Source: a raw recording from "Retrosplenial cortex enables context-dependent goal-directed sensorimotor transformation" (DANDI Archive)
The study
Thirsty head-fixed mice lick for water after a brief whisker deflection, rewarded only while one of two background noises plays; licking after a tone is always rewarded. The authors image the left dorsal cortex and, in some sessions, aim a blue laser at one site per trial to excite inhibitory neurons and so silence it locally.

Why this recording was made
It is one of many sessions collected to ask how context changes cortical activity from sensation to movement, and was not chosen for what it shows. jRGECO1a reports population calcium (brighter is more); the VGAT-ChR2 line is inferred. One widefield dF/F panel through the skull, no single cells; anterior right, lateral up, midline at bottom; pixels 27.8 µm. Four 5 s trials are joined, so the picture jumps at 5, 10 and 15 s; 0.1 s per frame. Brown noise throughout (whisker unrewarded). Whisker at 1.0 s (laser x 27%, y 89%) and 6.0 s (x 49%, y 60%), no lick response; no stimulus at 11.0 s, no lick response; tone at 16.0 s, lick about 16.3 s, water. Laser lasts 1 s from each trial time, at an off-brain-view control site (off the left edge) in the last two. Bright laser spots are light artefacts; blood changes are uncorrected; other movements are unlisted.

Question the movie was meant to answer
Where and when does cortical fluorescence change around each stimulus, laser period and lick, and do trials differ?

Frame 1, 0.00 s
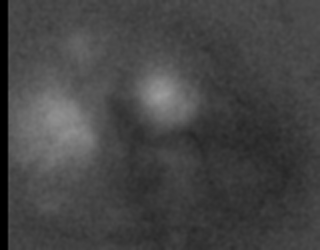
The left dorsal cortex is a set of connected areas, here read out as summed calcium from many neurons. In mice, a whisker deflection normally reaches the contralateral barrel cortex via brainstem and thalamus, then recruits secondary somatosensory and whisker motor cortex; frontal areas help turn that input into licking. The experiment asks how background noise gates this route. Brown noise makes the whisker unrewarded, so the coming deflection should be sensed but need not drive a lick. The laser should excite ChR2-bearing inhibitory neurons, which release GABA and quiet nearby pyramidal cells. In this first trial it targets a posterior site near the midline.

One second before that stimulus, the cortex is already active, and unevenly so. jRGECO1a signal is raised in a compact lateral, mid-cortical patch, probably somatosensory cortex, and in a broader posterior patch, probably visual cortex; a fainter one lies posterolaterally. Frontal and medial cortex sit lower. With no whisker stimulus or laser yet, these patches probably reflect spontaneous activity or unlisted whisking or body movement. Blood-volume changes could contribute, and a thin dark curve beside the mid-cortical patch is probably a vessel. Any whisker response must be judged against this uneven, changing starting state.

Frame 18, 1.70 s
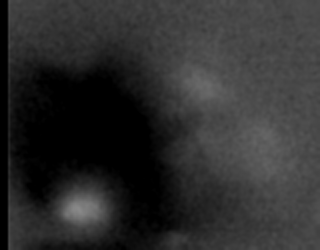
Before any stimulus, cortical activity rises, falls and rises again. The posterior and lateral patches strengthen together by 0.30 s, the lateral one extending anteriorly. By 0.80 s central and frontal cortex is low, and at 0.90 s activity returns posteriorly and reaches forward into probable barrel cortex, as in a spontaneous or movement-linked wave.

The whisker deflection therefore finds barrel cortex already active. Its jRGECO1a signal only holds level as a compact focus at 1.00 s while visual cortex behind it falls, leaving a fading curved band at 1.10 s that is gone by 1.40 s. In other recordings of this study a whisker deflection raised this area by 1-2% within one frame; no such step shows here, though the falling background could hide a small one. Frontal signal recovers gradually.

Fluorescence then falls deeply: in visual cortex by 1.10 s, around the laser spot (itself a light artefact) by 1.20 s, centrally by 1.40 s and across most posterior cortex by 1.70 s, while frontal areas stay modestly raised. ChR2-driven GABA release may start this, with lost excitation to connected areas spreading it. The end of the earlier wave or a blood-volume change could contribute; one trial cannot separate them.

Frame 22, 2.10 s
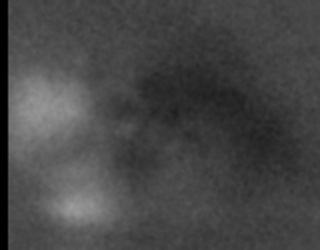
Posterior cortex is abruptly released from its low state as the 1 s laser period ends. Until 2.00 s it stays deeply reduced, with only a brief, weak recovery posterolaterally at 1.80 s and a small lateral patch, possibly somatosensory, at 1.90-2.00 s. One frame later, jRGECO1a signal is above its surroundings in the posterior area active before the stimulus, probably visual cortex.

This timing ties the low to the laser period and weakens slow blood-volume decline as the main cause. When ChR2-bearing neurons stop firing, GABA release falls and pyramidal cells can fire together; rebound excitation after such inactivation is well documented (PMC6892606). A spontaneous wave could coincide. Signal at the laser site grows after the light goes off, so residual light cannot explain it; rebound is likelier, with fading blue-light photoactivation of jRGECO1a adding to it.

Frontal cortex moves the opposite way: its raised activity fades by 1.90 s, and by 2.10 s a low band runs from lateral mid-cortex into frontal cortex. Nothing here resembles a sustained frontal drive toward licking, consistent with the absence of a lick response.

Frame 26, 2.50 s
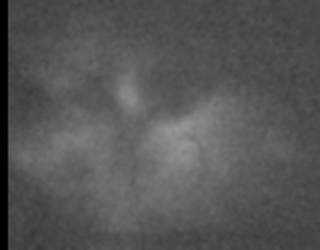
Activity that returned in posterior cortex now sweeps forward into central cortex, then dies away behind. By 2.20 s the probable visual patch and the laser-site signal have merged into one active posterior region, with weaker jRGECO1a signal already in central cortex and small lateral mid-cortical foci. The low band retreats to the anterolateral frontal edge, deepens at 2.30 s and is gone by 2.40 s. Posterior signal then declines while central-medial cortex, probably limb or trunk sensorimotor areas, stays active and extends anterolaterally by 2.50 s.

This sequence fits synchronous firing after release from inhibition, passed on through cortico-cortical or thalamic connections and then ended by recurrent inhibition and adaptation. A spontaneous or movement-linked wave could look the same. Its speed argues against blood volume as the main source.

At 2.50 s a compact patch, probably barrel cortex, becomes active again, 1.5 s after the whisker deflection. That is too late for a direct sensory response, so whisking or ongoing network activity is likelier.

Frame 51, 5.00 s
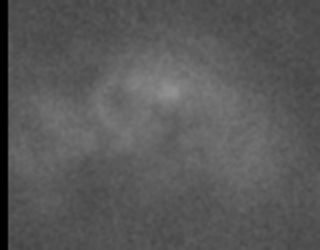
Lateral sensorimotor cortex takes over from the central-medial areas, with activity changing location rather than simply fading after the laser. By 2.90 s, jRGECO1a signal has shifted to an arc from lateral mid-cortex into anterolateral and frontal cortex. It surges at 3.00-3.20 s, reaching about 7% in anterolateral somatosensory cortex, close to the tongue and jaw area, with a smaller rise in frontal motor cortex. Self-generated mouth or face movement could engage this sensory-motor pair, though no lick response was recorded. The arc persists more weakly at 3.30 s, while cortex at the former laser site dips, perhaps through adaptation after the rebound or a vascular change. At 3.80 s a posterior patch, probably visual, joins the lateral areas.

Posterior cortex drops at 4.00-4.10 s, and a second surge of similar size follows at 4.20 s. It lies farther back, in rostral barrel or neighbouring face cortex, and is much weaker by 4.60 s. At 3.2 s after the whisker deflection it cannot be a direct sensory response; whisking or face movement, returning as touch signals through the thalamus, is likelier, though spontaneous activity would fit too.

The 5.00 s frame opens the second trial, so its weaker lateral activity is a new baseline, not continued decay.

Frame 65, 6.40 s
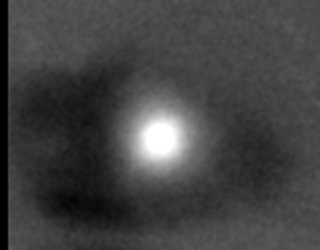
Somatosensory and probable visual cortex are already active before the second whisker deflection, and both lose that activity as the laser comes on over central cortex. From 5.20 to 5.90 s, jRGECO1a signal strengthens in lateral mid-cortex, probably barrel cortex, with a posterior patch alongside, as in spontaneous or whisking-linked activity.

The loss starts across most areas in the first laser frame, 6.00 s. Probable barrel cortex falls by about 3% within 0.2 s, where a whisker response would have raised it. By 6.20 s a low zone surrounds the laser site and a separate frontal patch, probably motor cortex, is low, while the posterior patch is only fading. By 6.40 s posterior cortex has fallen deepest, especially near the midline. ChR2-driven GABA release probably silences the target, though the glow hides it, and connected areas then lose excitation.

The frontal fall, opposite to trial one, may reflect the new target. The posterior fall recurs although the laser has moved, so trial one's fall need not be specific to its site: a whisker-evoked, network-wide quiet phase is also possible.

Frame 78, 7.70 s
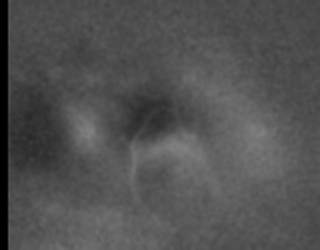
Low activity persists around the new laser site while posterior cortex flips between quiet and less quiet states. Probable visual and posterior-medial cortex rise together at 6.60, 6.80 and 7.00 s but drop by 2-3% at 6.70 and 6.90 s, so they do not recover steadily. Swings about 0.2 s apart fit the 5 Hz oscillation shared by mouse visual and retrosplenial cortex (PMC12894671), although at 0.1 s per frame a faster rhythm, including the pulse, could look the same. A low ring around the central target lasts to 7.00 s, and the separate frontal low deepens to 6.70 s before easing. ChR2-driven GABA release in the target, with lost excitation around it, fits this sustained part; one trial per site makes it tentative.

By 7.30 s, after laser offset, the ring has broken up and medial-frontal cortex is modestly raised, as expected when GABA release stops. Rebound is weaker than in trial one. Visual cortex instead dips again and stays modestly low at its posterior edge to 7.70 s, with no light on. By then jRGECO1a signal marks a compact patch just anterior to it, an arc near the former target and a frontolateral band, probably renewed sensorimotor activity. Cortex just lateral to the target stays low, through lingering suppression or blood change; the thin curved lines are probably vessels.

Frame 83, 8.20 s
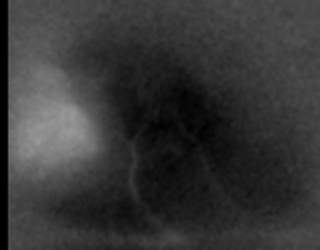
Probable visual cortex becomes strongly active as a whole area, and sensorimotor cortex then falls quiet. From 7.80 to 8.00 s, the compact posterior patch spreads posteriorly until jRGECO1a signal fills a region with a sharp anterior edge, as expected if activity recruits one connected area and largely stops at its border. The region stays active through 8.20 s. Frontolateral activity returns only briefly at 7.90 s.

The low lateral to the former target extends anteromedially. Between 8.10 and 8.20 s, central, frontal and posterior-medial cortex drop together, with vessels standing out because they change less than the surrounding tissue. This is too abrupt for blood volume alone, and the spared posterior area argues against simple dimming.

With the laser off for over a second, direct GABA-driven silencing is unlikely. A spontaneous network shift, or an end to whisking or body movement, is plausible. The spreading also weakens lingering laser suppression as the explanation for the earlier low.

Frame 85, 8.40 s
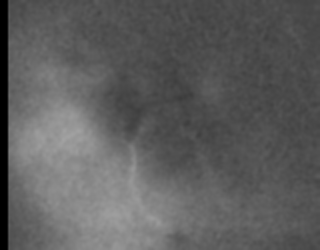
The quiet phase ends within about 0.1 s, as activity crosses from probable visual cortex into posterior-medial cortex, probably retrosplenial and neighbouring areas. By 8.30 s the visual patch is stronger, and tissue near the midline that was among the lowest now shows raised jRGECO1a signal, joining it in one posterior region. Central cortex partly recovers with a faint focus, while a low band still runs from lateral mid-cortex to frontal cortex. By 8.40 s that band has lifted, visual cortex is fading, and a weaker pocket stays low lateral to the former target.

This posterior-to-frontal recovery resembles the coordinated quiet-to-active transitions known in resting mice, probably carried by cortico-cortical and thalamic excitation; an unlisted movement could also trigger it. It is too quick for blood volume alone. A similar posterior merging and forward spread followed laser offset in trial one, so that sweep need not have been post-inhibitory rebound: here the laser has been off for over a second.

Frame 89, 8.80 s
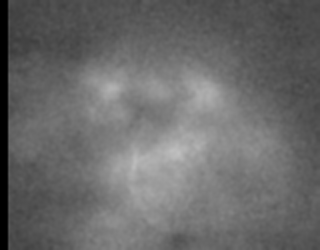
Activity passes from posterior cortex to lateral somatosensory cortex, then recruits central-medial areas. jRGECO1a signal fades first in posterior-medial cortex by 8.50 s, while probable visual cortex declines more slowly. By 8.60 s two neighbouring foci appear in lateral mid-cortex, probably barrel and adjoining somatosensory areas. By 8.70 s they have become an arc with a new posterior focus, alongside a modest frontal patch, just as posterior-medial cortex reaches its lowest point. One frame later that low has largely lifted and a broad central-medial region is active, including the former laser target.

Separate foci rather than one advancing front qualify the earlier posterior-to-frontal picture: lateral cortex is probably recruited through long-range cortical or thalamic inputs. At 2.6 s after the whisker deflection, self-generated whisking or limb movement is likelier than a direct response, though spontaneous activity would fit. Strong activity at the target argues against lasting silencing there; the pocket lateral to it is filling but remains relatively low.

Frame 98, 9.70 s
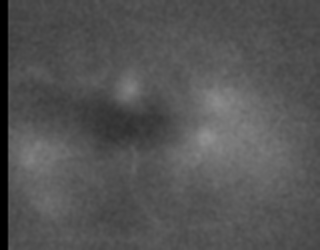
Activity splits into a posterior and an anterior domain while the cortex between them falls quiet. After a general decline at 9.00 s, central-medial activity shrinks to a compact patch and fades by 9.20 s, as posterior-medial cortex drops sharply and begins recovering by 9.40 s. Meanwhile probable visual cortex strengthens, and the lateral arc shifts anteriorly to peak at 9.40 s in probable forelimb or face somatosensory cortex, with signal reaching frontal areas. Self-generated face or limb movement could engage this sensory-motor loop, though spontaneous activity would fit too.

At 9.50 s a low opens between the domains, first from central cortex to the midline. By 9.70 s it has moved laterally and deepened next to a compact active focus, possibly in barrel cortex. Lost excitation or local surround inhibition could produce such a sharp contrast. The low overlaps the pocket lateral to the former laser target, but it deepens anew 2.7 s after laser offset, which favours ongoing network dynamics over lingering suppression. Frontal activity is now only modest.

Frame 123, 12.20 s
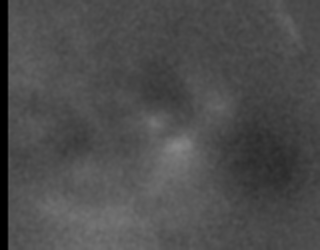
Trial three shows that posterior cortex can fall silent without a whisker deflection or a laser aimed at imaged cortex. From the trial's start at 10.0 s to 11.0 s, lateral somatosensory and probable visual cortex are active. At 11.10 s, just after the control-site laser starts, jRGECO1a signal drops posterolaterally and in a posterior-medial band, briefly sparing a small visual focus. The low flickers, then fills posterior cortex by 11.80 s. Lateral activity first broadens into central and frontal cortex, probably during whisking or other movement, and then shrinks to an anterolateral patch.

Posterior cortex stays low to 12.10 s and has largely recovered by 12.20 s, just after laser offset. That timing at both ends makes the light a likely cause: the control site lies just behind visual cortex, so scattered light could reach ChR2, and inactivation spreads well beyond the light (PMC6892606). The mouse seeing the flash is the other possibility. In another mouse of this study, visual cortex likewise falls during control-site light and recovers after it. Chance timing of a spontaneous shift remains possible.

Frontal cortex is now low, and only small central foci stay active, so no sustained drive toward licking appears.

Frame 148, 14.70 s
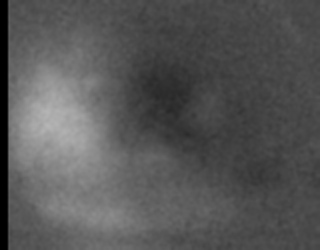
Probable visual cortex and somatosensory cortex take turns being active, although the laser is off and nothing is delivered. By 12.50 s, jRGECO1a signal surges in visual cortex, joined by a posterior-medial band, probably retrosplenial cortex, while lateral mid-cortex to frontal cortex is low. At 12.90 s almost the whole cortex drops for one frame, posterior-medial areas deepest; visual cortex returns weakly, then is low at 13.30-13.40 s. By 13.70 s a compact lateral patch between the whisker and jaw areas leads, and by 13.90 s there are separate foci, one near auditory cortex although no tone is played. The lateral focus flickers, flaring at 14.10 s and persisting at 14.30 s inside a low, as surround inhibition or lost excitation could produce. At 14.50 s posterior cortex falls deeply, and within 0.2 s visual cortex swings from 3% below to 5% above baseline with its medial partner, while the lateral site is among the lowest.

The first surge could be rebound or a response to the laser's end, but its near-repeat 2.7 s after offset needs neither. The deep posterior falls, each one or two frames long, likewise need no light. This strengthens the case for spontaneous switching between connected networks, probably through cortical and thalamic loops, with whisking or arousal as possible triggers. Frontal cortex shows no sustained rise.

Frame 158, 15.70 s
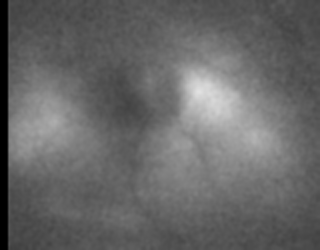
Anterolateral sensory and frontal cortex become strongly active together before the fourth trial's tone, so neither the tone nor a rewarded lick can be the cause. This trial opens at 15.00 s with separate foci in probable barrel cortex and activity in probable visual cortex. Central-medial cortex falls deeply at 15.10 s; by 15.20 s the barrel foci are gone and a low runs from there into frontal cortex, while visual cortex stays strongly active. Recurrent inhibition and adaptation could end the barrel activity, but the wider fall suggests a network shift.

By 15.40 s jRGECO1a signal rises in two linked foci, probably face or forelimb somatosensory cortex and motor cortex, while barrel cortex stays low to 15.60 s. Their near-simultaneous return beside a still-quiet area suggests reciprocal sensory-motor connections or shared thalamic input, perhaps during mouth or limb movement. By 15.70 s the sensory focus is stronger, central-medial cortex has joined, and the barrel low has eased. Any tone or lick response must be judged against this raised, changing baseline.

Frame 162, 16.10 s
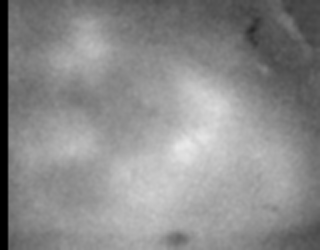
The tone probably starts a rapid switch from sensory input to movement, out of a fading baseline. Anterolateral somatosensory activity peaks at 15.80 s and has more than halved by 16.00 s, so the next rise is not simply carried over. At 16.00 s a new posterolateral focus appears, in the right place for auditory cortex. It strengthens by 16.10 s, fitting the fast thalamic relay of sound, though frame timing is too coarse to measure the delay. In another session of this mouse a tone activates the same place equally fast; a weaker patch there without a tone at 13.80 s shows it is not exclusive to tones.

By 16.10 s jRGECO1a signal has jumped across central-medial, sensory and frontal cortex, peaking in a compact central focus, about 0.2 s before the reported lick. This probably combines arousal, lick preparation and the start of face or body movement, before water can contribute. Sharp contrasts at the anterolateral edge suggest the brain shifts, so motion may add to the jump. Control-site light alone is an unlikely cause: no such cortex-wide jump was noted in trial three.

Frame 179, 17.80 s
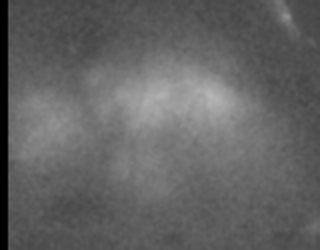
The lick and water engage a sustained mouth-and-motor state that outlasts the tone response and was absent from the three no-lick trials. By 16.40 s, just after the reported lick, jRGECO1a signal is strongest in anterolateral cortex, probably face or tongue-jaw somatosensory cortex, and raised through frontal and central-medial areas. Touch and movement feedback, motor commands and reward-related arousal probably sustain it to 17.00 s, perhaps through repeated licking. The rise of over 6% exceeds the roughly 2% frontal and jaw-area changes around licking in the study's calcium-insensitive control, so blood or motion alone is unlikely. The possible auditory focus fades meanwhile.

Visual and posterior-medial cortex fall sharply by 16.40 s. Posterior-medial cortex soon recovers, but visual cortex mostly stays low, with brief upward swings, until 17.10 s. It climbs from 17.20 s, after laser offset. This again fits stray control-site light, although competition with the licking network could also hold it down.

From 17.10 to 17.30 s frontal and anterolateral signal falls by about a third or more, while central-medial cortex, probably limb or trunk areas, peaks at 17.10 s and fades gradually to 17.80 s. Licking may be ending, but laser offset coincides, and brain motion may contribute. By 17.80 s lateral somatosensory and visual activity resembles the pre-tone pattern.

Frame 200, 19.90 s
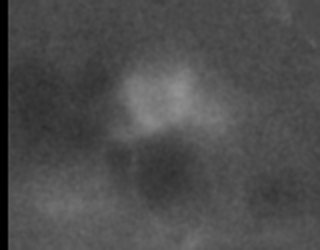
Lateral somatosensory cortex stays engaged after the lick response while probable visual cortex disengages, and the cortex then splits sharply. jRGECO1a signal persists in two neighbouring areas, probably barrel and face or forelimb cortex, with modest spread frontally to 19.30 s. Continued whisking, licking or grooming could sustain this, but no movement is listed. At 18.70 s posterior cortex drops abruptly for one frame, deepest posteromedially; visual signal then stays weak or low.

By 19.60 s the probable rostral barrel or face focus surges to about 8% while posterior cortex again falls very low, deepest posteromedially. Lost excitation or competition between networks could produce this opposition; a blood-volume change may add to it. By 19.80-19.90 s posterior-medial cortex has rebounded above its surroundings, new lows occupy central-medial and medial-frontal cortex, and the lateral activity has weakened.

These deep falls come 1.7 and 2.6 s after laser offset, so posterior cortex can go quiet without light, but they last only one or two frames, unlike the second-long low in trial three's laser period. The tone trial's sustained anterolateral-frontal activity around licking remains the clearest difference, though from one trial.

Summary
The mouse's dorsal cortex works as linked sensory, motor and association areas whose excitation and inhibition continually reshape which areas are active. jRGECO1a signal shows this before any stimulus: lateral somatosensory and probable visual cortex are already raised at 0.00 s. Barrel cortex is active again at 0.90 s, just before the first whisker deflection; after laser onset a deep posterior fall develops and lifts at 2.10 s. Face-area cortex surges without a recorded lick response at 3.10 s. In trial two, a low persists around the central laser target to 7.00 s and breaks up by 7.30 s, while posterior cortex flickers. With the laser off, activity fills visual and posterior-medial cortex (8.20-8.40 s), then returns to sensorimotor areas. Trial three has no stimulus, yet posterior cortex falls from 11.10 s, recovers at 12.20 s, and swings from deep low to surge at 14.50-14.70 s. In trial four, the tone precedes a widespread rise (16.10 s), followed by sustained anterolateral and frontal activity around licking until about 17.0 s. Brief posterior falls return at 18.70 and 19.60 s.

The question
This movie answers it partly. Fluorescence changes around every event, and the tone trial differs most: a probable auditory focus appears at 16.00 s, broad sensorimotor activity at 16.10 s, and lick-period anterolateral-frontal activity at 16.40-17.00 s. None of the no-lick trials showed this sustained pattern. Neither whisker deflection gives a clear barrel response: in trial one the patch was already active at 0.90 s, and in trial two the area falls at once. Visual cortex is lower during all four laser periods than before them, even at the control site, so this posterior low is not specific to the target. The sustained low around the central target (6.20-7.00 s) supports local silencing, from one trial. Stimulus, laser site and licking change together, so their effects cannot be separated, and context cannot be tested under one noise.

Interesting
1. Visual and posterior-medial cortex often rise and fall together within 0.1-0.2 s (6.60-7.00, 12.90, 14.50-14.70 s), while lateral cortex is sometimes opposed and sometimes co-active. Five-hertz oscillations shared by visual and retrosplenial cortex are known (PMC12894671). The coupling is fairly clear, the rhythm uncertain at this frame rate. Faster imaging with haemodynamic correction and face and pupil video would test it.

2. Posterior cortex falls just after control-site light starts without a stimulus (11.10 s) and recovers by 12.20 s, just after laser offset. Another mouse of the study shows the same. Stray light reaching ChR2 or the mouse seeing the flash could explain this. Light is not always needed: falls here at 14.50, 18.70 and 19.60 s are brief, and a laser-free session of this mouse has longer, interrupted ones. Confidence is moderate. Randomised no-laser trials, shielded light and ChR2-negative mice would separate these.

3. A lateral somatosensory patch between the whisker and jaw areas flares at 14.10 s, survives inside a low at 14.30 s and is among the lowest tissue at 14.70 s. Recurrent inhibition or adaptation may end its activity, although lost thalamic input or blood-volume change could contribute. The swing is clear, the mechanism a guess. Mapping face and barrel cortex with single-whisker and lip touches, then recording pyramidal and inhibitory neurons there, would test it.

